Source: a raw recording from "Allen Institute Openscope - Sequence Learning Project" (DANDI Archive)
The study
Head-fixed mice on a running wheel passively watch three 2 s greyscale natural movie clips (A, B, C) while two-photon microscopy images four visual cortical areas at two depths each. Random-order sessions come before and after training on the fixed sequence A-B-C. The collection was made to ask whether cortical neurons come to predict a learned sequence, and whether this is common to several areas.

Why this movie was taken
It is one random-order excerpt of many, not chosen for its content, after 3 recorded training sessions and 65 min into the session. Awake male mouse 695164 (144 days, Cux2-CreERT2;Camk2a-tTA;Ai93), primary visual cortex, 167 µm deep. GCaMP6f in upper-layer excitatory neurons brightens when a cell fires. Left: fluorescence, fixed contrast. Right: same field as dF/F against each pixel's clip median, 0% black to +124% white; flickering speckle is noise. Pixels 1.2 µm; 142 frames over 59.32 s (about 0.42 s apart), each averaging 4 raw frames, so fast events are blurred. Motion-corrected, cropped, shrunk, smoothed. Stimuli change about every 2 s from -1.2 s: A B C grey B C grey B B B C C C grey grey grey B A A B A A B C grey A A C B grey grey. Running, 3 s means: 28-68 cm/s.

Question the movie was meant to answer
Which cells change fluorescence, when, and does any change relate to clip, grey screen or running?

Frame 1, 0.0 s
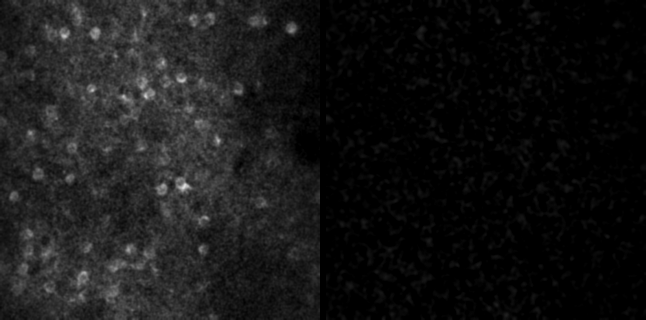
Excitatory neurons of layer 2/3 in primary visual cortex are at or near their usual fluorescence, although clip A has been playing for about 1.2 s and the mouse is running. These pyramidal cells receive visual drive from layer 4 and recurrent input from their neighbours, while local inhibition, which is unlabelled here, holds their firing sparse. When a cell spikes, calcium enters through voltage-gated channels and GCaMP6f brightens, then fades over several hundred milliseconds, so the signal is a slow, smoothed report of firing.

Dozens of somata appear as rings because the sensor fills the cytoplasm and is largely kept out of the nucleus, a sign of healthy expression. The haze between them is neuropil, the mixed dendrites and axons of many cells; the dark gap at one edge is probably a blood vessel's shadow. Brighter rings need not be more active, since expression and focus differ between cells. In dF/F no soma stands out from the speckle.

The experiment asks which cells respond to which clip. Locomotion is known to raise gain in mouse V1, but with running continuous throughout, its effect will be hard to separate. Random order also means that a single excerpt cannot demonstrate sequence prediction.

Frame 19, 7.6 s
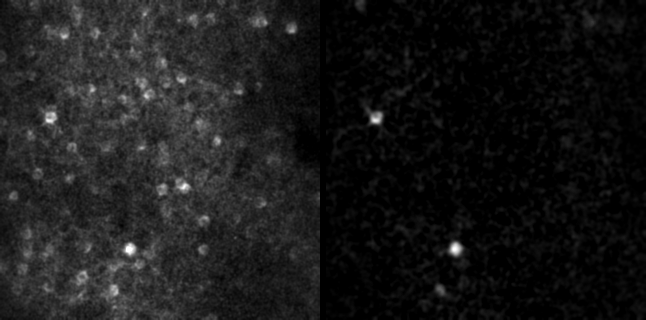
Layer 2/3 is firing sparsely, in brief turns: a few pyramidal cells respond while most neighbours stay near baseline. In the first clip B, a left-hand ring-shaped cell lights strongly with its dendrites at 1.7 s and a bottom neuron rises weakly at 1.7-2.1 s. An upper neuron then brightens from 2.5 s along with its proximal dendrites, probably as back-propagating spikes open calcium channels there. It peaks at 2.9 s, across the switch to C, and is near baseline by 3.8 s, when two other cells are active during C; an upper-central cell follows at 4.2-4.6 s. Such a quick fall suits a short burst followed by calcium extrusion and GCaMP6f decay.

No soma stands out just after grey onset (5.0 s), yet two cells brighten later in grey (6.3 s) and two more by 6.7 s, so firing here does not require a movie; spontaneous or running-related input could drive it.

Now, about 0.8 s into the next B, the left-hand ring is bright again beside a lower cell, and the bottom neuron is weaker. The ring and the bottom neuron are candidate B responders, though two presentations cannot establish that. Because different scattered cells fire while running continues, running alone is unlikely to set which ones respond.

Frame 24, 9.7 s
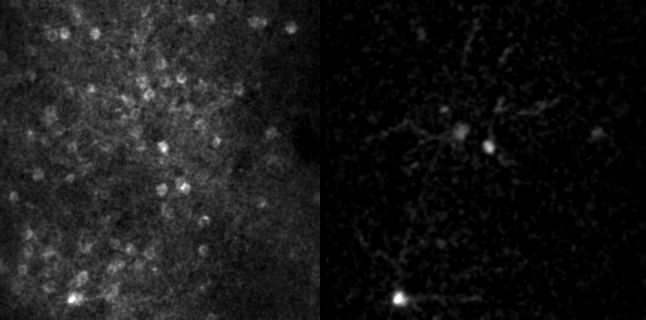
Firing passes from one small set of layer 2/3 cells to another as clip B gives way to C, within a few hundred milliseconds. The two bright B cells end separately: the lower one is near baseline by 8.0 s, while the left-hand ring is still bright then and faint at 8.4 s. The bottom neuron, weak at 7.6 s, becomes the brightest cell at 8.0 s, about 1.2 s into B, and fades by 8.8 s, so cells probably follow different moments of the clip, not simply its onset.

At 8.8 s the upper neuron brightens strongly with its radiating dendrites, then dims within two frames, which suggests a brief burst whose spikes invade the dendrites. It also burst at the end of the first B, starting before C, so late B content may drive it, although a response to the B-to-C switch remains possible.

About 0.9 s into C, a lower-left neuron and a compact central one are active. Beside the latter, a dim, diffuse soma among lit dendrites may lie slightly out of focus. The lower-left and diffuse cells were also the pair active at this phase of the first C (3.8 s), which makes them candidate C responders.

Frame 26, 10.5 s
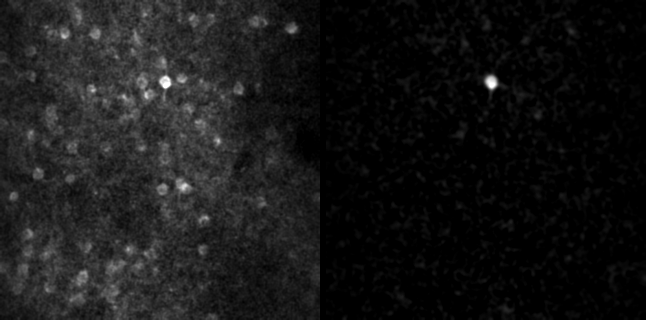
Layer 2/3 hands its firing to a different cell late in clip C. By 10.1 s the lower-left neuron and the compact central one have dimmed sharply, and by 10.5 s both are near baseline. The diffuse soma fades more slowly between 9.7 and 10.1 s, so it probably fired slightly longer. The dendrites seen at 9.7 s are lost in the noise by 10.1 s while somata still glow. Thin processes clear calcium faster than cell bodies because of their larger surface relative to volume, though their weaker signal would also disappear sooner.

About 1.7 s into C, an upper-central neuron goes from baseline to very bright within one frame, which suggests a burst of several spikes. A short process lights below the soma, probably a proximal dendrite. It fires nearly alone, before grey begins, so grey onset is unlikely to be the trigger. The same neuron rose 1.4-1.8 s into the first C (4.2-4.6 s), so a late moment in C is the likelier drive, though two repeats cannot rule out spontaneous input.

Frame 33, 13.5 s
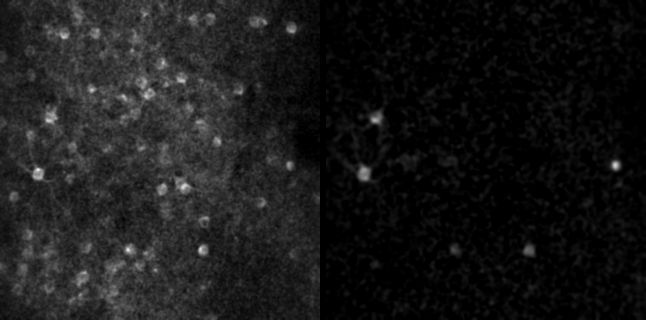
Layer 2/3 goes almost silent in early grey, then fires sparsely before and after clip B returns. The upper-central neuron that was bright late in C falls nearly to baseline by 10.9 s, so its burst was probably short. A central ring-shaped cell is weakly active then, but that averaged frame spans the switch to grey. At 11.4 and 11.8 s no soma stands out clearly, consistent with reduced visual drive despite continued running.

A lower-right neuron rises from 12.2 s, still in grey, and is very bright with radiating dendrites at 12.6 s. Its soma stays bright at 13.0 s and is much dimmer by 13.5 s, so its burst began before B. A top-edge neuron, one of the cells active late in the previous grey, lights more weakly at 12.6 s. Spontaneous input could explain both, but the repeat hints at cells that prefer a blank screen; neither is evidence of prediction.

About 0.7 s into B, the left-hand ring, a lower left-hand soma with lit dendrites, and a small right-edge cell are active, with a weaker lower cell. The ring fired at a similar phase of both earlier Bs, which makes clip-locked firing plausible.

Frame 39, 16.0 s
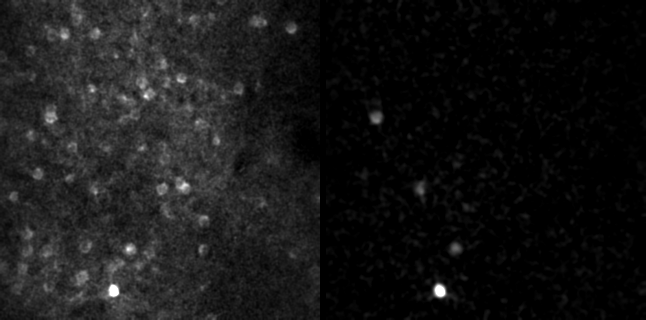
Some layer 2/3 cells now look locked to particular moments of clip B, which restarts at about 14.8 s. The upper left-hand ring is active at 13.5-13.9 s, near baseline by 14.7 s, and bright again at 15.6 s, each time about 0.8 s into B, matching its activity in the two earlier Bs. The bottom neuron peaks at 13.9 s, fades, then peaks again now, both about 1.1-1.2 s into B and close to its phase at 8.0 s. A lower cell, weak at 13.5 s, returns more strongly at 15.6 s. Recurring visual features are the likeliest drive, since running is continuous.

Not every cell repeats in step. The lower left-hand neuron fires strongly at 13.9-14.3 s; its dendrites go dark before its soma, and it has not refired 1.2 s into the second B. The right-edge cell also stays quiet, so adaptation, response variability or spontaneous input remain possible.

The upper neuron bursts again at 14.7 s, late in B, as it did at the end of both earlier Bs (2.5-2.9 and 8.8 s). This time another B follows, not C, so its firing does not depend on C arriving.

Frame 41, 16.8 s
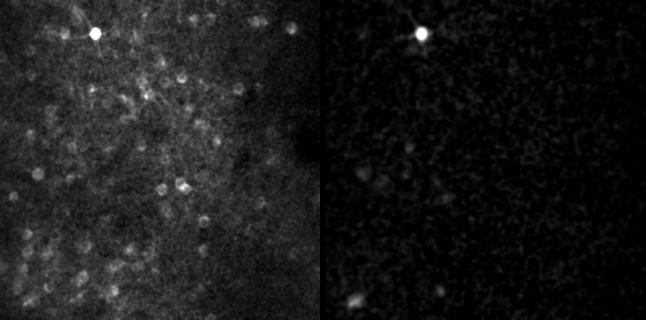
Layer 2/3 keeps relaying its firing between small groups of cells as the second B ends. The upper left-hand ring is nearly back to baseline by 16.4 s, while the bottom neuron is still bright then and weak by 16.8 s, so its burst probably ran longer or was stronger. At 16.4 s, about 1.6 s into B, two neighbouring left-hand cells and a weaker upper cell respond, and all have faded markedly 0.4 s later. One of the pair is the lower left-hand neuron that fired about 1.1-1.5 s into the preceding B, so it repeats, but weaker and later.

By 16.8 s the upper neuron has gone from baseline to very bright with radiating dendrites, again suggesting a strong burst that invades them. It is a different cell from the weaker one just below it. It has now fired near the end of four Bs, twice before C and twice before another B. That favours late B content over the identity of the incoming clip, although a response to the clip change remains possible. A lower-left cell also appears at this switch, with its trigger unresolved.

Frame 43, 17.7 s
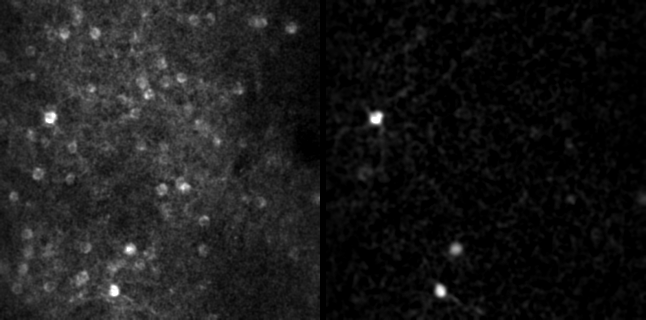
Clip B, restarted at about 16.8 s, is again recruiting a recognisable layer 2/3 group, which strengthens the case for clip-locked firing. By 17.2 s the upper neuron and the lower-left cell are near baseline, so both bursts ended around the clip switch and neither cell kept firing into the new B. Few somata are active at that point; a lower cell is just starting to rise.

At 17.7 s, about 0.9 s into B, that lower cell is brighter and the bottom neuron fires strongly with a lit process, probably a dendrite. The bottom neuron has now responded at a similar phase of three consecutive Bs, so three repeats have not abolished its response through adaptation. A left-hand soma also jumps from barely visible to very bright within one frame, and is probably the upper ring seen about 0.8 s into earlier Bs. Shared visual features remain the likeliest drive, with local inhibition probably keeping the responding group small.

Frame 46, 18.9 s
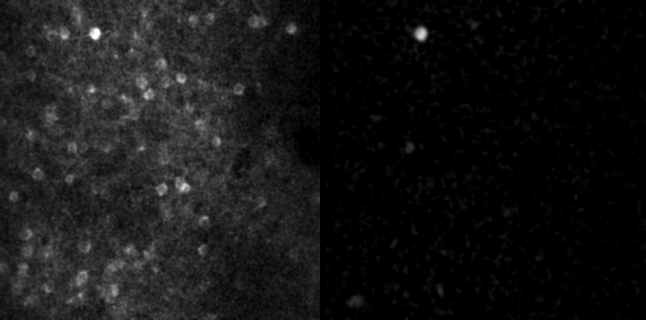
Layer 2/3 completes its mid-B response and passes activity to the upper neuron near the switch to C (about 18.8 s). The bottom neuron brightens further to a peak at 18.1 s, about 1.2 s into B, remains bright at 18.5 s and is nearly at baseline now, so its peak falls close to its phase in the preceding Bs. The left-hand soma fades mainly between 18.1 and 18.5 s, while the lower cell is already weak at 18.1 s. These staggered declines fit different burst times or strengths followed by calcium clearance. A small central-left cell also peaks at 18.1 s. It fired at this phase of three earlier Bs (2.1, 8.0 and 16.0 s), so it is a good B candidate despite its brief, weaker responses.

The upper neuron has begun to brighten by 18.5 s, so late B content probably started its burst, with further spikes and calcium build-up raising it now. It has done this near the end of every B so far. The faint lower-left soma seen at 16.8 s and a dim left-hand ring, which also accompanied the upper neuron at 8.8 and 16.8 s, appear now; either could reflect late B, the clip change or spontaneous input.

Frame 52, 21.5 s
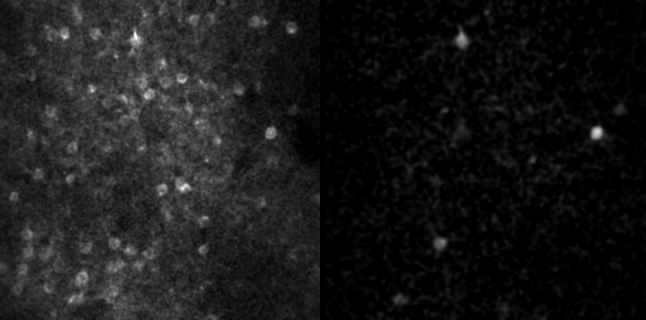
Clip C now appears to recruit a recurring layer 2/3 group, distinct from the B group. The late-B upper neuron falls nearly to baseline by 19.4 s, so its burst ended around the switch. Long thin dendrites then light in the central field before their diffuse soma is clear, as expected if the soma lies slightly out of focus. At 19.8 s, about 1 s into C, that soma, a lower-left neuron, a right-hand cell and a lower cell are active. The first two resemble those seen 0.9 s into the earlier C, making C-locked drive plausible.

Most fade sharply by 20.2 s, when an upper-central neuron takes over until 20.6 s, perhaps the earlier late-C cell. It is near baseline just after C restarts (about 20.8 s). By 21.5 s the right-hand and lower cells refire, with the lower-left and diffuse cells weak; the earlier phase could explain this. An upper neuron with a short lit process, absent at 19.8 s, may reflect response variability.

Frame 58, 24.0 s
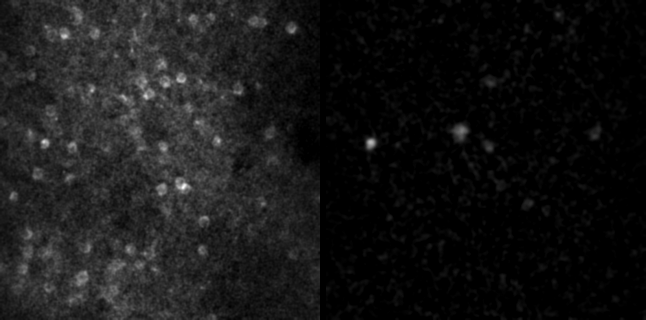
Layer 2/3 repeats much of its C sequence when the clip restarts at about 22.8 s, but individual response strengths vary. In the second C, the right-hand cell peaks at 21.9 s as a left-hand cell appears. The upper-central neuron takes over at 22.3 s, about 1.5 s into C, close to its phase in the preceding C, then nears baseline by 23.1 s. Few cells are active around the restart, so the switch itself recruits little firing here.

At 23.6 s, about 0.8 s into C, the diffuse soma refires with long dendrites that are mostly lost by 24.0 s while the soma glows. A compact central cell also fires, with a short process. The left-hand cell then returns at 1.2 s, nearly its earlier phase, supporting C-locked drive.

The diffuse cell is stronger than in the second C, whereas the right-hand cell is weaker and the upper neuron with the short process stays quiet. Uniform adaptation or a shared running gain cannot explain these opposite changes; cell-specific input or inhibition probably contributes.

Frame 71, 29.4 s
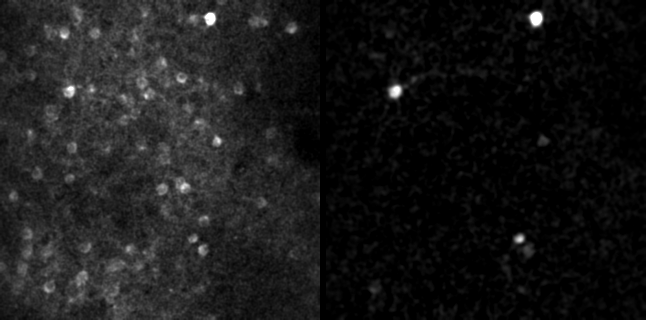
Layer 2/3 shifts from brief relayed bursts under clip C to prolonged firing by a few cells in grey. The upper-central neuron bursts to the display limit at 24.4 s, about 1.5 s into C and so at its usual phase, and is fading at 24.8 s beside a weaker neighbour. By 25.7 s no soma stands out clearly, consistent with lost visual drive.

The quiet is short. A top-edge neuron rises at 26.1 s, about 1.2 s into grey, and stays intensely bright from 26.5 to 29.4 s. GCaMP6f decay alone cannot hold it up that long, so it probably keeps spiking. A left-hand neuron dims until about 28.2 s, then re-brightens with a long thin process, probably a dendrite invaded by a fresh burst. A right-hand neuron is brightest at 27.8-28.6 s and falls by 29.4 s, while a lower cell that joined it at 28.2 s stays up.

All four also fired late in the first grey (6.3-6.7 s), so grey seems to recruit a recurring group after more than a second. Neurons suppressed by contrast are known in mouse V1 (PMC6119723), but that delay is long for simple release from visual suppression, so recurrent or arousal-related input probably contributes. Their different time courses argue against one shared signal.

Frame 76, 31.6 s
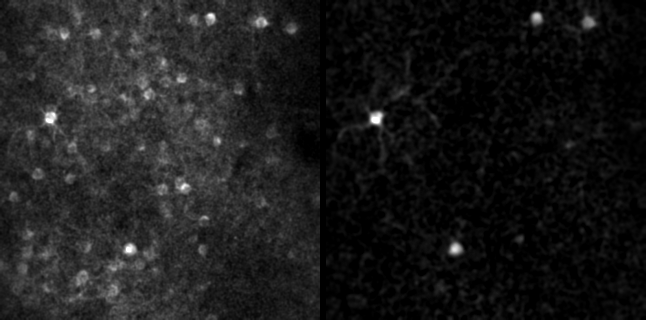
Layer 2/3 switches from prolonged firing in grey to a newly recruited group once clip B returns at about 30.8 s. The grey-active cells end separately: the left-hand neuron peaks around 29.9 s and falls mainly from 30.3 to 31.1 s, so its decline probably began before B. A right-hand cell peaks at 30.3 s and is gone by 30.7 s, while the lower cell fades steadily. The top-edge neuron dips at 29.9 s and recovers by 30.3 s, which supports continued spiking. It drops only between 31.1 and 31.6 s, after B starts; inhibition recruited by the clip could explain this, but so could its burst simply ending.

By 31.6 s, about 0.8 s into B, another left-hand neuron goes from baseline to very bright with radiating dendrites, alongside a lower and an upper-right cell. The first is probably the upper ring active at this phase in earlier Bs. Its return after 12 s without B favours clip content over the preceding stimulus.

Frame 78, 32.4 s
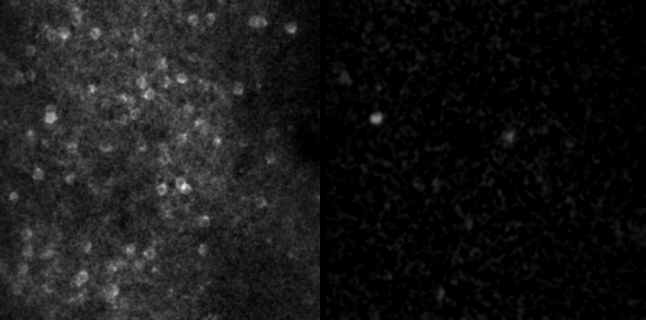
Layer 2/3 moves through its mid-B response and becomes quieter late in the clip. By 32.0 s, about 1.2 s into B, the lower cell and the two top cells have fallen close to baseline, so their bursts were probably short. The left-hand ring loses its dendritic signal by then, but its soma stays bright and fades only partly by 32.4 s, which suggests a stronger or longer burst and slower somatic calcium clearance.

The bottom neuron fires at 32.0 s and is almost at baseline one frame later. Its phase matches the earlier Bs, and this B follows grey, so clip content is a better explanation than the preceding clip. Its briefer response shows that strength still varies between repeats. Two weak cells lie between them at 32.0 s: the fainter is the central-left B candidate, again at its usual phase but weaker, and the brighter one above it is a different cell with no clear earlier B response.

At 1.6 s into B, only a dim, diffuse central cell and a faint upper-left one appear. The neighbouring left-hand pair seen at this phase at 16.4 s is not evident, so its tuning to B remains doubtful.

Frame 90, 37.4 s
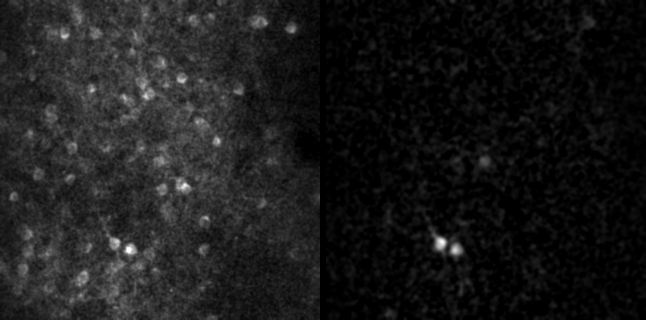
Layer 2/3 becomes nearly silent across two presentations of clip A (32.8-36.8 s), then fires again once B returns. As the left-hand ring clears its remaining calcium, the upper neuron goes from baseline at 32.4 s to its peak at 32.8 s, is already halved by 33.2 s and nears baseline by 34.5 s. Its rise falls in the frame at the B-to-A switch, as in earlier Bs that led to C or to B, so late B content is likelier than any particular following clip.

No soma stands out at 34.9 or 35.8 s. A dim bottom-left cell appears late in each A (34.5 and 36.6 s), too weakly to classify. So a movie alone does not guarantee firing in this plane. A's features may suit few of these cells' receptive fields, or inhibition may hold them down; continuous running clearly is not sufficient drive.

Now, about 0.6 s into B, two neighbouring lower neurons fire strongly. One is the lower B cell; the other, with a lit process that is probably a dendrite, occupies the place of the lower cell of the C run (19.8-23.6 s), so that cell is not C-selective. A central cell is weakly active. The upper left-hand ring is not yet active, slightly before its usual phase.

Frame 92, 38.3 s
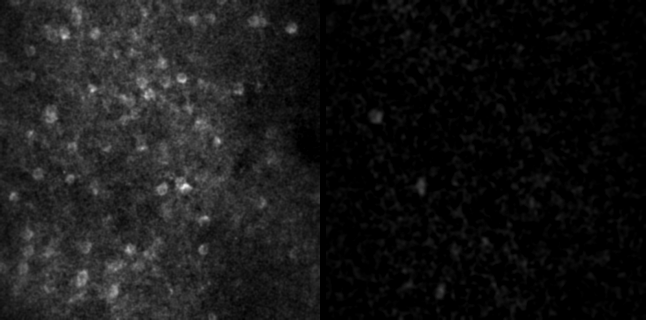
Layer 2/3 again relays firing through clip B, then quietens by about 1.5 s into it. The two lower neurons switch off in turn: the one with the lit process is almost at baseline by 37.9 s, while the lower B cell stays bright then and is gone by 38.3 s, probably because its burst lasted longer.

The bottom neuron, absent at 37.4 s, is very bright at 37.9 s, about 1.1 s into B, and only faint one frame later. Its phase has survived B following another B, grey and now A, which favours the clip's own content as the drive. Its brief response resembles that at 32.0 s.

The left-hand ring, the earlier B cell, rises only weakly and remains dim at 38.3 s, later and weaker than usual. Its input or local inhibition may differ on this repeat. The weak central-left cell also appears, at the phase where it fired at 18.1 s and faintly at 32.0 s, making it a better B candidate.

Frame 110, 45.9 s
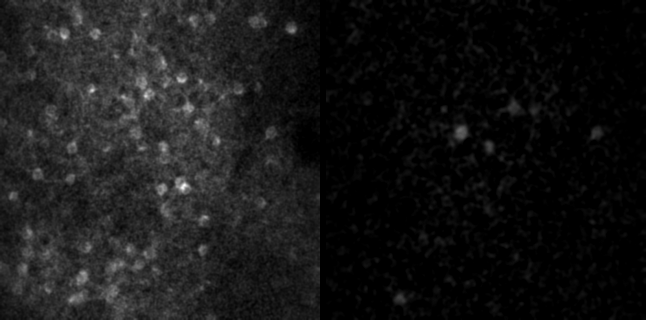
Layer 2/3 ends clip B with a strong burst, falls nearly silent through another A pair (38.8-42.8 s), then repeats its B and C responses. The upper neuron is above the display limit at 38.7 s with long radiating dendrites, once more just before the clip switch, and has faded to a trace by 39.5 s. No soma stands out at 40.8 s and only faint ones at 42.1 s, which repeats the weak recruitment by A.

About 0.5 s into B, the lower neuron with the lit process at 37.4 s fires again. The bottom neuron is very bright at 43.8-44.2 s and the left-hand ring moderately so. At 1.8 s into B, the bottom neuron is fading, the ring is dim, and the upper neuron is intense with radiating dendrites. This last burst begins before C, so late B content is its likeliest drive.

At 45.4 s, 0.6 s into C, long dendrites light around a central soma, the diffuse C responder. By 45.9 s the dendrites are gone, while that soma, its smaller neighbour, a right-hand cell and a weaker lower-left neuron glow, all earlier C responders. A dim upper cell is new here. This C follows A-B, but similar firing after other orders needs no sequence prediction.

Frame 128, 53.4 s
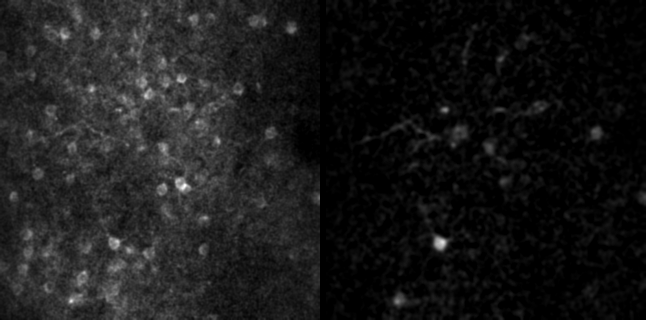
Layer 2/3 fires in grey, quietens through a third A pair, then reassembles its C group. The central ring-shaped cell that lit at the C-to-grey switch at 10.9 s is active again just after this one (47.1 s). Late in grey (48.4 s) three others are active; two are the top-edge and lower cells of the earlier grey group, and the top-edge one peaks at 48.8 s, which strengthens the case for a delayed grey response. During A (48.8-52.8 s), recruitment is weak again. The exception is an upper-central neuron active at 49.2 s and, with lit processes, at 50.9 s; it occupies the place of a dim cell seen in C at 45.9 s, so it may not be C-selective.

About 0.6 s into C, the diffuse central soma, its smaller neighbour, the right-hand cell and the lower-left cell from 45.9 s refire, joined by a very bright lower cell, the one also active in C at 19.8-23.6 s. C now follows A directly, so its content explains this better than the learned order. Long dendrites light beside the central soma, consistent with early dendritic calcium that clears quickly, and a compact bright spot among them is probably a thicker stretch of dendrite.

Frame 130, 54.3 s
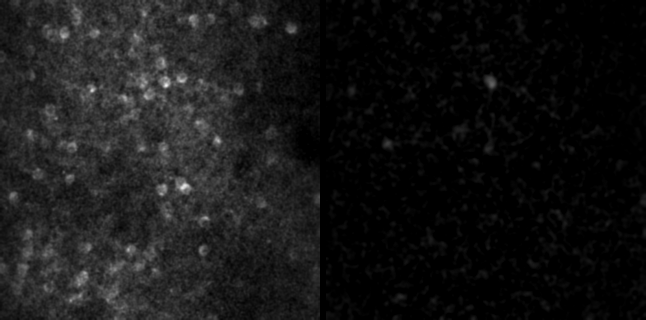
Layer 2/3 hands firing from its mid-C group to the upper-central neuron, repeating the order seen in earlier C presentations. By 53.9 s, about 1.1 s into C, the compact spot and the long dendrites have almost disappeared together, as expected if the spot is dendritic, and the lower and lower-left cells are dimming. The diffuse central soma still glows and the right-hand cell is slightly brighter, so both probably fired a little later or longer. By 54.3 s this group is near baseline, except for a trace in the central soma, as calcium is cleared.

The upper-central neuron now rises from baseline within one frame, about 1.5 s into C, at its usual late-C phase but much more weakly than at 24.4 s. A faint process below it may be its dendrite, although it reaches the fading smaller central cell and could belong to that cell. Its timing here, with C following A, favours a late moment in C as the drive, while its weakness shows that strength varies between repeats. A weak left-hand cell also appears, its tuning unresolved.

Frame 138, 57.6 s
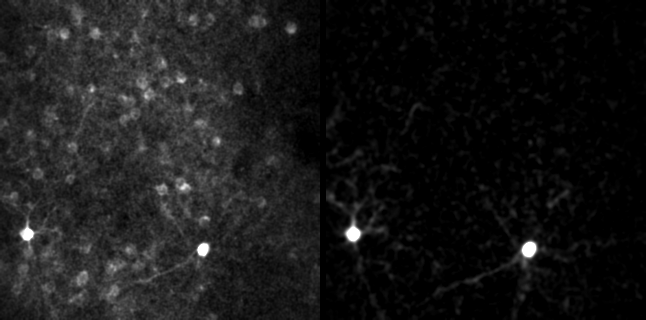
Layer 2/3 again relays firing through clip B (54.8-56.8 s), then two neurons burst strongly in early grey. By 54.7 s, around the C-to-B switch, the upper-central neuron has faded and a lower cell lights with dendrites, so its trigger is unclear. The left-hand ring, that lower cell and an upper-right cell are active 0.7 s into B. The bottom neuron is very bright at 1.2 s and dims one frame later. At 56.8 s the upper neuron is above the display limit with radiating dendrites, at the end of B as before, though grey now follows; it has halved by 57.2 s. These phases match earlier Bs, and this B follows C, further supporting clip content over the neighbouring clips. A weaker upper cell at 56.4 s is the one with a short process seen in C at 21.5 s, so it is not tied to one clip.

By 57.2 s, in grey, a lower-left and a lower-right neuron have risen; by 57.6 s both are intense with long dendrites, suggesting continued spiking that invades them. The lower-right neuron is the one that fired in grey at 12.2-13.0 s, so early-grey quiet is not a rule, and some cells favour grey at varying delays. A delayed response to clip offset is possible, but spontaneous or running-related input could equally drive them.

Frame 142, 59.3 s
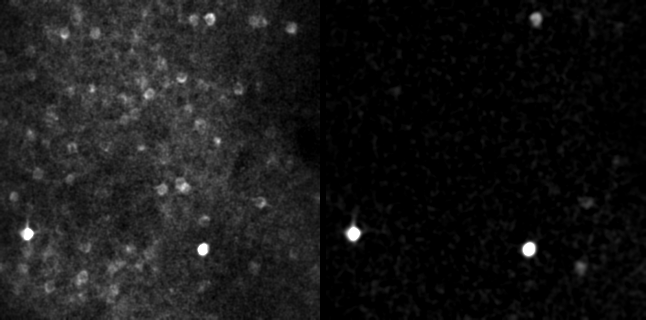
Two layer 2/3 neurons hold high calcium deep into grey while most neighbours stay quiet, resembling the prolonged firing in the earlier long grey. Both somata remain above the display limit through 59.3 s, so a slow decline would be hidden, but 1.7 s is long for GCaMP6f decay alone and repeated spiking is likely. Their dendrites mostly fade by 58.9 s, consistent with weaker firing and faster calcium clearance in thin processes. The lower-right neuron's long dendrite is lost at 58.1 s and faintly back at 58.5 s, either from a fresh burst or a small focus shift.

The top-edge neuron rises at 58.9 s and strengthens by 59.3 s, about 2 s after grey began. It has now done so in all five grey periods, after 1.2-2.0 s each time, and two right-hand cells appear weakly. Such activity without a movie points to recurrent or arousal-related input, or to cells that clips suppress.

Across this excerpt, recurring B and C responses follow clip content despite different preceding clips, a few cells return late in grey, A recruits few cells, and continuous running leaves its own effect unresolved. Prediction remains untested.

